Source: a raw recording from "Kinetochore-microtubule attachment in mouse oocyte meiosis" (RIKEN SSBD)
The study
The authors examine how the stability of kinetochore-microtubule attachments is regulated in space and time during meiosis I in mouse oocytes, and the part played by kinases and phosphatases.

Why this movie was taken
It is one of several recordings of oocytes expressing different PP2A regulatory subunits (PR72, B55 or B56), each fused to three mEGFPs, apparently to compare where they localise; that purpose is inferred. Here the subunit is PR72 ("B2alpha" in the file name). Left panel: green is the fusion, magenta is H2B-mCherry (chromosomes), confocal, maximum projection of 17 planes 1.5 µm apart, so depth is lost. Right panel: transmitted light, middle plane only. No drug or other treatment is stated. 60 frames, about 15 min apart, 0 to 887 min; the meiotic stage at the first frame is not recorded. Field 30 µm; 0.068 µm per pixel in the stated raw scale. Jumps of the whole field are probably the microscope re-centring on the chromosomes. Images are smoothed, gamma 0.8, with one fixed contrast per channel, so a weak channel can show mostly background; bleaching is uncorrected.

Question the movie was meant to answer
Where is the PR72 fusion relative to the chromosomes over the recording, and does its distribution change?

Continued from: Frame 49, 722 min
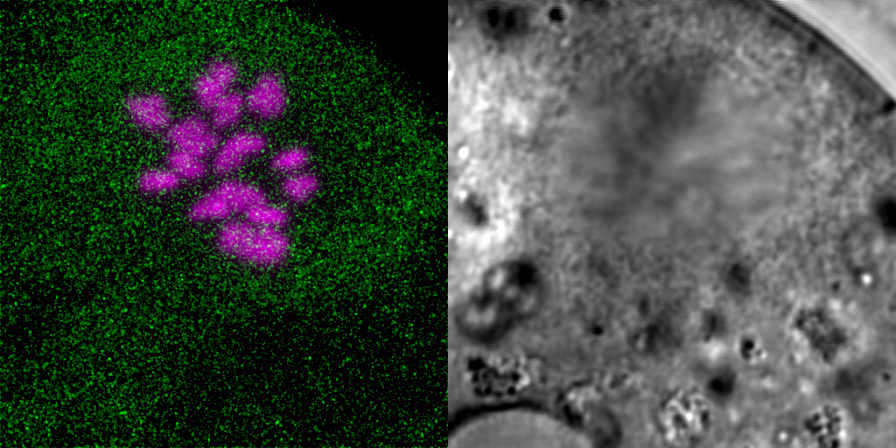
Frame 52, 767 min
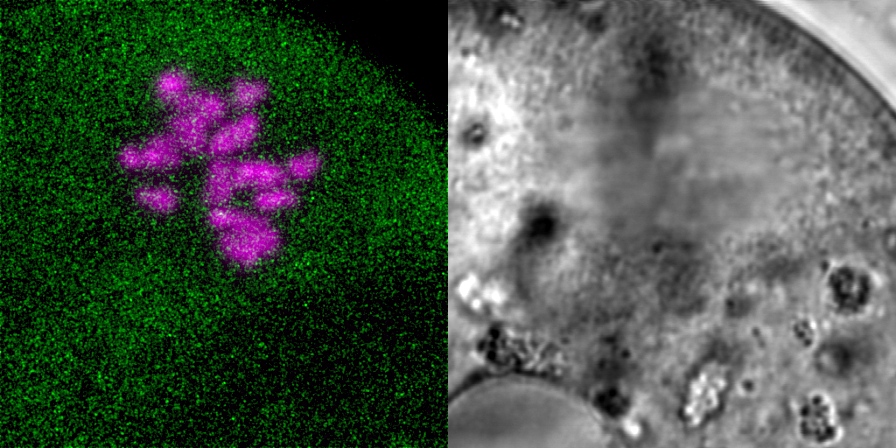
The oocyte remains in prometaphase II: its probable spindle keeps moving the dyads without holding them in a metaphase plate, about 5.5 h after anaphase I. Neighbours repeatedly cluster and part over these 45 min, yet the set still spans roughly 13 to 14 µm each way. This continued exchange of positions fits attachments being made, lost or corrected, although spindle turning and overlap in projection could explain part of it.

By 767 min many dyads form a loose, oblique file about 12 µm long, with others left on both sides. Several bodies in and beside it are elongated along the streaks of the granule-poor zone, which run across the file toward the cortex. This supports a bipolar spindle with partial alignment, but earlier groupings did not last. Nothing resembles anaphase II.

PR72 keeps its uneven distribution: it is strongest in the finely granular cytoplasm between spindle and cortex, about a quarter weaker over the chromosomes, and falls sharply on the deeper side where large vesicles begin. This lasts while overall brightness rises and falls, so it reflects where the fusion sits rather than a passing fluctuation. Its specks over the chromosomes form no paired foci, so there is still no visible kinetochore recruitment.

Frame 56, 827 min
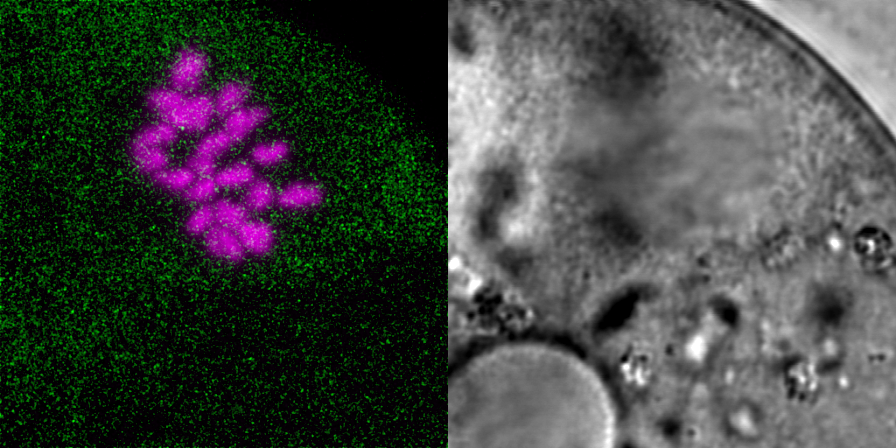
The oocyte is gradually improving alignment in prometaphase II, but still has no tight metaphase plate about 6.5 h after anaphase I. The oblique grouping seen at 767 min has lasted an hour as a broad band, unlike earlier groupings. Across its long axis the set has narrowed from about 12.5 to 10 µm. An outlying dyad on the inner side was drawn toward the others by 812 min, but one on the cortical side remains.

Many dyads were stretched in parallel at 782 min, roughly along the granule-poor zone's streaks, which supports spindle forces on sister kinetochores. Tilting of the spindle could contribute to the narrowing. Incomplete alignment suggests attachments are still being corrected; whether the fusion or imaging slows this cannot be judged from this oocyte alone.

PR72 is dimmer overall by 827 min, within earlier fluctuations, and remains strongest in the cytoplasm between the spindle and the cortex. Even at 812 min, when dyads were well separated, it formed no paired foci.

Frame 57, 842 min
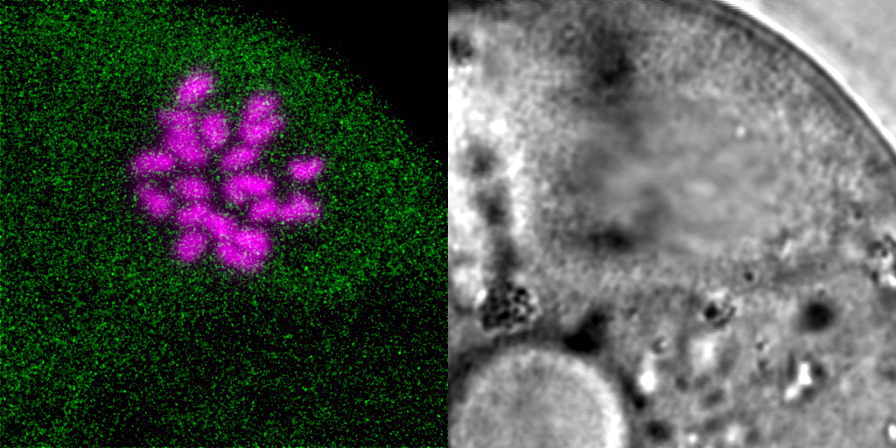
The oocyte has lost some of its alignment and remains in prometaphase II, so the gradual improvement described at 827 min was not sustained. Its dyads, crowded into an oblique band at 827 min, have parted into more distinct bodies with gaps between them. The set is now rounder, about 14 µm long and widened from roughly 10 to 12.5 µm. One dyad moved about 2 µm toward the cortex relative to its neighbours, joining the existing outlier on that side, while two bodies nearby closed up.

These uncoordinated moves probably reflect labile sister-kinetochore attachments still being corrected, although a small turn of the spindle could open the band in projection. Several dyads stay elongated toward the cortex, like the streaks in the smooth zone, so the inferred spindle probably persists. This is not anaphase II: no two sets are moving apart.

PR72 is brighter again in the cytoplasm, within earlier fluctuations, and weaker between chromosomes. Even these better separated dyads carry no paired foci.

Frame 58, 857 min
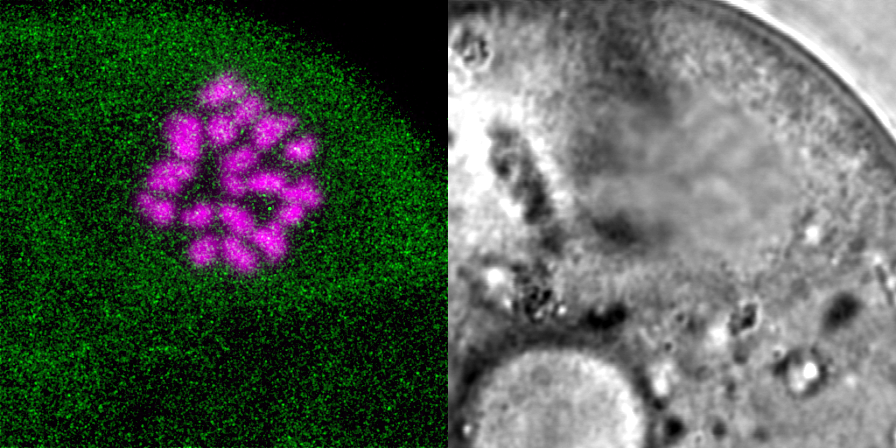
The oocyte is still in prometaphase II: its dyads have spread further apart within the probable spindle rather than aligned, about 7 h after anaphase I. The set keeps its overall size, about 12.5 by 13.5 µm, but the crowded cluster on one side has opened into several bodies and the chromosomes now surround small chromatin-free gaps. The outliers on the cortical side now have close neighbours, so the oblique band of 827 min is lost.

Elongated dyads point in more varied directions than at 782 min, so a shared pull is less evident. Labile attachments would explain this, as would a spindle turned partly end-on. The granule-poor zone shows wavier streaks, some of which may be the chromosomes themselves. Nearby organelles have shifted by a few micrometres, so cytoplasmic movement could also help turn the spindle.

PR72 is brighter in the cytoplasm, within earlier fluctuations, and remains weak in the gaps between dyads. No paired foci mark kinetochores.

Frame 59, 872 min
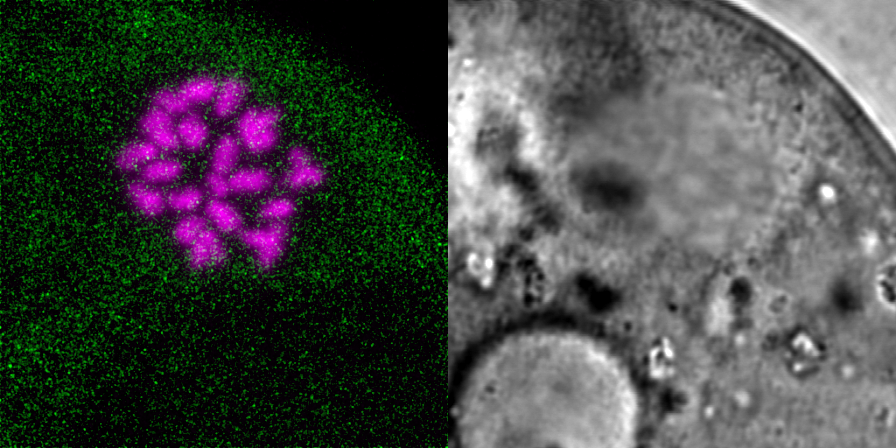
The oocyte is still in prometaphase II, and its dyads are spreading slightly rather than congressing, about 7.25 h after anaphase I. The set has widened from about 12.5 to 14 µm, and its chromatin-free gaps are larger. A crowded clump on the inner side has opened into separate bodies, while two dyads at the end of the group have closed up and the cortical outliers have gathered into a cluster set apart from the rest. Several central dyads, however, keep their arrangement, so this is local reshuffling, not anaphase II.

Labile sister-kinetochore attachments could explain these mixed moves. The open, rounded pattern and loss of clear streaks in the granule-poor zone also fit a spindle turning more end-on, so poor alignment may be partly a matter of viewpoint.

PR72 is dimmer, especially deeper in the cytoplasm, within earlier fluctuations. It remains weak between dyads, and the specks over them form no paired foci, giving no sign of kinetochore recruitment.

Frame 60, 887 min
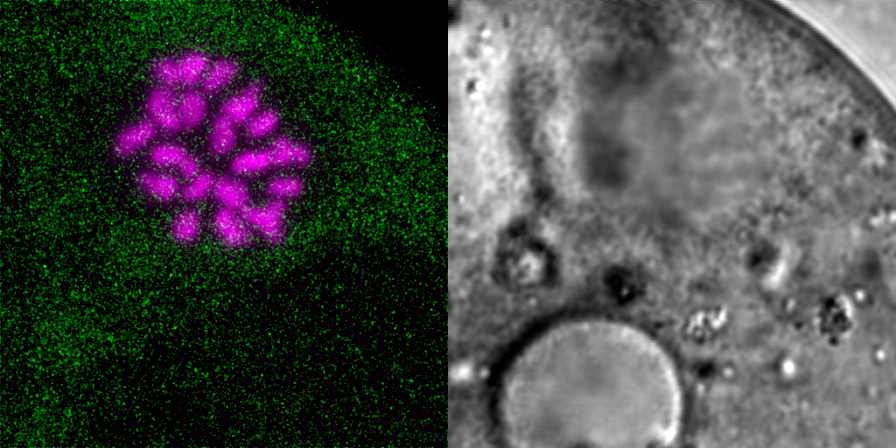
The oocyte ends the recording still in prometaphase II, with its dyads reshuffled but neither aligned nor separated, about 7.5 h after anaphase I. The cortical outliers set apart at 872 min now lie end to end with a neighbour, so they have been drawn back or brought into line by spindle turning. The set remains about 13 µm across, with chromatin-free gaps, and about 19 bodies can be told apart, close to the full 20 dyads. Several elongated dyads again point obliquely toward the cortex, and faint streaks have returned to the granule-poor zone, so the inferred spindle probably persists; others point elsewhere. Labile attachments fit this, but viewpoint may hide some alignment. A B55-expressing oocyte recorded in the same way made a compact meiosis II plate about 6 h after its own anaphase I, so such imaging does not always prevent alignment; any effect of the PR72 fusion remains unknown.

PR72 is about 40% weaker over the chromosomes than in the cytoplasm 3 to 6 µm away, with no paired foci. Across the recording it first lost its nuclear deficit at envelope breakdown, then became displaced from the chromosome and spindle region, and from about 601 min lay in a brighter collar of cytoplasm around the spindle, most clearly toward the cortex. Overall signal also fell by more than half, which bleaching or loss of protein could explain. A small kinetochore pool below the noise cannot be excluded.

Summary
Mouse oocytes wait in prophase I, then build a spindle without centrosomes and align chromosomes by correcting microtubule attachments. This oocyte began with an intact germinal vesicle and resumed meiosis between 15 and 30 min, when envelope and nucleolus disappeared, probably through CDK1. Its chromatin compacted by 45 min, then resolved into scattered bivalents by 105 min. From about 180 min, bivalents stretched in parallel, suggesting a bipolar spindle pulling homologous kinetochores, although microtubules were unlabelled. They split briefly into two clusters at 256 min, then gathered into a band without forming a tight plate. Homologues separated between 421 and 436 min. The set probably retained in the oocyte packed together by 451 min, then reopened from 511 to 586 min into condensed bodies, probably dyads; no nucleus re-formed, though brief partial decondensation is possible. These kept reshuffling in probable prometaphase II, improved alignment briefly until 827 min, and were still unaligned at 887 min. Polar body completion was never shown.

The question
The movie largely answers this. The PR72 fusion is cytoplasmic and its distribution changes. It is kept out of the nucleus (0 min), spreads nearly evenly at envelope breakdown (30 min), then becomes about 20 to 40% weaker over the chromosomes than in cytoplasm several micrometres away (105 to 887 min), with a brief near-even phase at 526 to 541 min. Arcs of brighter cytoplasm flank the inner set at 436 min, and from about 601 min a collar around the meiosis II spindle is roughly two to three times brighter than deeper, vesicle-rich cytoplasm. A similar collar with a dim spindle region appears around the meiosis I chromosomes of two other PR72 oocytes, so it is unlikely to be only depth or re-centring. No persistent paired foci mark kinetochores, whereas B56 recorded in the same way shows clear foci on meiosis I chromosomes and B55 gathers in the spindle on both sides of a meiosis II plate. Strong chromosome or kinetochore enrichment of PR72 is therefore unlikely, but noise, projection and 15 min sampling could hide a small or brief pool. Total signal fell by more than half; bleaching and protein loss cannot be separated.

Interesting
1. The intact nucleus held less fusion. PR72 may lack nuclear import, but three mEGFPs alone add about 80 kDa, so size could limit entry; B55 and B56 fusions with the same tag are also low in the nucleus, which fits. The deficit is fairly certain, its cause is not. Compare 3mEGFP alone, a smaller tag and antibody staining of endogenous PR72.

2. PR72 collects around the spindle but not in it. In meiosis I, mouse oocytes surround the spindle with ER-like vesicles and mitochondria (PMC6959240), so the fusion may follow organelles, or their autofluorescence may add to a weak signal. The pattern is fairly certain, its cause is not. Image uninjected and 3mEGFP oocytes with ER and mitochondrial dyes.

3. Anaphase I followed a loose band rather than a tight plate, and dyads remained unaligned about 7.5 h later, although congression in meiosis II usually takes about 70 min (PMC6680117). The meiosis I checkpoint is known to respond weakly to a few misaligned bivalents (PMC3898714), or spindle tilt may have hidden a plate. Labile attachments, fusion expression, phototoxicity or a face-on plate could explain the later delay; a B55 oocyte imaged alike did form a compact plate, so imaging alone is a weaker explanation. A smooth, chromatin-free body about 12 µm wide at 887 min may be a vacuole, but a large rounded body already lay beside the nucleus at 0 min and others occur in the other oocytes, so it is poor evidence of late stress. Poor alignment is moderately likely; its cause is unknown. Label microtubules and kinetochores, image faster in 3D, and test uninjected and 3mEGFP controls.

